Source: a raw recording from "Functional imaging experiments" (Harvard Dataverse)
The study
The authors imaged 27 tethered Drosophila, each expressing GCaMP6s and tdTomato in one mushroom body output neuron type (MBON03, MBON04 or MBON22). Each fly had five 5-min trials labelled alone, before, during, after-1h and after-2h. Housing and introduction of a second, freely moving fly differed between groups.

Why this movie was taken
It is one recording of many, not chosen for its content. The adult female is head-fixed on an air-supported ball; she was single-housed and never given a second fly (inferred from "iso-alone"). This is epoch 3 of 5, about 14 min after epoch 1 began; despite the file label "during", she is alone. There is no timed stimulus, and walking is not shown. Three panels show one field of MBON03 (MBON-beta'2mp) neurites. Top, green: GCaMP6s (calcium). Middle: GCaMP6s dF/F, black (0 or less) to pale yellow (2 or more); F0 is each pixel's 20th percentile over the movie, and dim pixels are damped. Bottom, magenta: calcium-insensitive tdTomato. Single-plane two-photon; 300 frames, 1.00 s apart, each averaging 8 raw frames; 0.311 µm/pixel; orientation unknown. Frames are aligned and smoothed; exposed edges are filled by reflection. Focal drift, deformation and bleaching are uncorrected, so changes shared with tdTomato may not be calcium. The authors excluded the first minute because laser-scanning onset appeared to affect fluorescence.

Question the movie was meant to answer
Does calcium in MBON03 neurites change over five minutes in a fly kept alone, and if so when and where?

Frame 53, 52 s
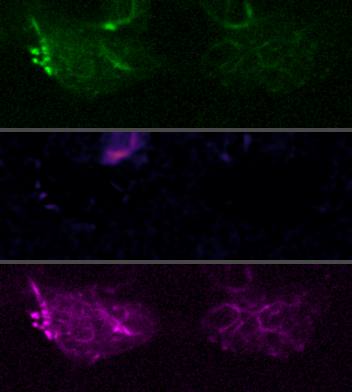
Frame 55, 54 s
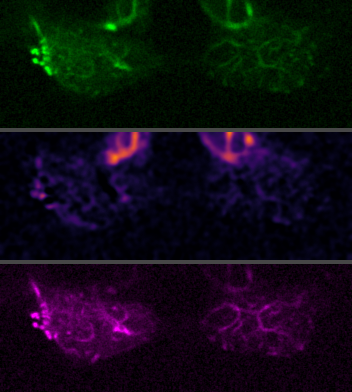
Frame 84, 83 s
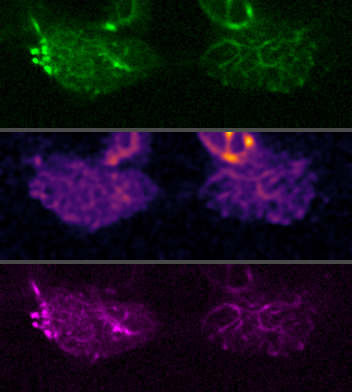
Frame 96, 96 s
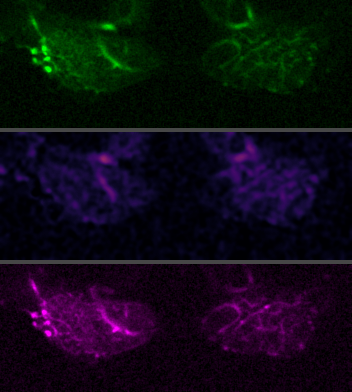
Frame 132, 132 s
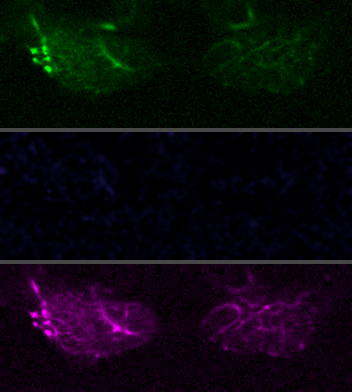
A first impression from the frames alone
Abrupt, stereotyped brain displacements come just before several bilateral MBON03 calcium bouts. Seen in frames: tdTomato branch patterns jump at about 53, 79, 109 and 246 s. GCaMP6s then climbs on both sides within a second or two and outlasts the jump, with no matching diffuse tdTomato gain. Jumps at about 128 and 218 s bring little, and the bout from about 139 s has no jump, so movement is neither sufficient nor necessary. The notes report the same average association across this fly's other recordings. Inference: a body movement, proboscis or gut contraction, or arousal change may share a cause with the drive to MBON03, so apparently stimulus-free activity may reflect the fly's own actions. The background does not mention this coupling.

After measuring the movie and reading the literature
Brain jolts often precede memory-centre output neuron bursts
In one fly left alone, 7 of 16 sudden brain shifts were followed within seconds by a clear calcium rise in one memory-centre output neuron type, more than chance predicts, although what the fly was doing is unknown.

What the fly was doing is untested: no ball, leg or proboscis data, no calcium-insensitive green control and no other fly were available. All counts below come from one fly.

MBON-beta'2mp (MBON03) is an output neuron of the fly's memory centre and reported to be wake-promoting. In this fly, alone and unstimulated, the red structural channel shows sharp pattern changes at frames 54, 80, 109, 128, 218 and 246. The displaced images are almost the same picture (r=0.96-0.99), mainly a change of depth or tilt. After 54, 80, 109 and 246 the green/red ratio climbs 0.3-0.5 log units on both sides; after 128 and 218 it does not. The bout at about 140 s has no large jump.

The obvious worry is that a new plane exposes brighter processes. The same displaced plane appears with and without a rise. At frame 120 of the 1-h recording the tissue is back one second later, while the ratio is up 39-69% for the next ten frames. Using only frames whose structure matches the pre-jump structure, the mean gain is 0.21 log units in 14 matchable events of 16 (p=0.0002; 6 of 14 exceed 0.2). Two measurements point the other way: regressing out red structure leaves only a weak effect, and sustained displacement correlates with the rise. Plane may add to amplitude.

Outside the first minute, 7 of 16 strong jumps were followed by a clear rise and 9 were not; the mean gain was 0.18 (p=0.0004). Of 16 bouts, 7 had a strong jump within 2 s, against 1.3 expected. The ratio usually crosses threshold 1-2 s after the jump, but frame 54 is unresolved at 1 s, and in the first recording calcium led one jump. The 'before' recording alone is not significant (p=0.15), and the 2-h recording has no strong jumps.

The best reading, inferred, is that a self-generated action displaces the brain and often accompanies entry into an active state that recruits MBON03. Direct mechanical or sensory drive is not excluded. Frame averaging hides sub-second order but could not produce a green-only rise lasting seconds.

The nearest paper opened, PMC10168698, reports brain-wide activity rising with walking, mostly at or after onset; dopamine neurons of the mushroom body do likewise. What is left as new is MBON-beta'2mp bouts timed to brain displacement. The source paper was not found. This is a new case of a known kind, and a reason to check 'spontaneous' MBON03 activity in this preparation against the treadmill record.

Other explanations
1. Focal-plane artefact creates the rise. For: structure plus slow trend accounts for 40-56% of ratio variance, and the regressed effect is weak. Against: the same displaced image with and without a rise; plane-matched test p=0.0002. Sole cause about 5%; a contribution to amplitude is likely.
2. Chance alignment of frequent bursts with frequent jumps. For: few events, one fly, thresholds chosen here. Against: p=0.0004, every leave-one-movie-out p at or below 0.003. About 10%.
3. Displacement itself (mechanical or proprioceptive) evokes MBON03 activity. For: 1-2 s lag in most clear cases. Against: f128, f218 and 'before' f156 shift without a rise. About 15%.
4. MBON03 or upstream circuits drive the movement. For: 'alone' f89, calcium first. Against: ratio slope before jumps not raised in any movie. About 5%.
5. Scan-onset transient: explains the first seconds of all five movies, not later events.

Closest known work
PMC10168698 (nearest; opened passages): all brain regions rise in walking bouts, flailing intermediate, grooming local; most activity starts at or after walk onset; cites mushroom body dopamine neurons tracking walking. Same: movement-linked central brain activity. Differs: measured behaviour; MBON-beta'2mp not singled out in the passages read. Left as new: MBON-beta'2mp bouts timed to brain displacement in an unstimulated fly.
PMC5732226 (review; opened passages): mushroom body dopamine neurons track walking and flailing; MBON-beta'2mp is wake-promoting and activated by wake-promoting dopamine neurons. Differs: no MBON03 recording tied to movement in the passages read.
PMC6395010 (opened passages): global rise with walking, strong in dopamine neurons; GFP controls for movement artefact. Differs: no MBON03 in passages read.
PMC7606933 (opened passages): bumblebee mushroom body extrinsic neurons follow walking speed and behavioural state. Differs: insect, spikes, no calcium imaging.
PMC9605690 (opened passages): corrects translation and deformation with the red channel in behaving flies; methods only.
PMC4416108 (not opened, abstract only): MBON-beta'2mp odour tuning and memory.

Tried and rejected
Plane change as sole cause: rejected by matched displacement without a rise and by the plane-matched test. Nearest-neighbour plane matching over the whole movie was ambiguous: neighbours often fell in other bouts. Jump size as predictor: none. Jump to ratio-slope cross-correlation: significant in during (p=0.005), after-1h (0.009), before (0.038); not in alone (0.15) or after-2h (0.10). At a looser jump definition within 3 s, 11 of 17 bouts had a jump, with per-movie chance of 4-33%. Red rises slightly after jumps when all are pooled (+0.008, p=0.02, N=48), far smaller than the ratio change. Behaviour videos were not in the openable list.
Processing: each frame averages 8 raw frames, so a jump blurs within 1 s and sub-second order is lost; rigid alignment leaves depth and deformation and could itself shift at a jump, but cannot make a green-only rise lasting seconds; reflected edges affect the looped processes at the top, which were not used in the statistics. Smoothing and gamma (inverted here) do not create the asymmetry. The dF/F panel was not used.

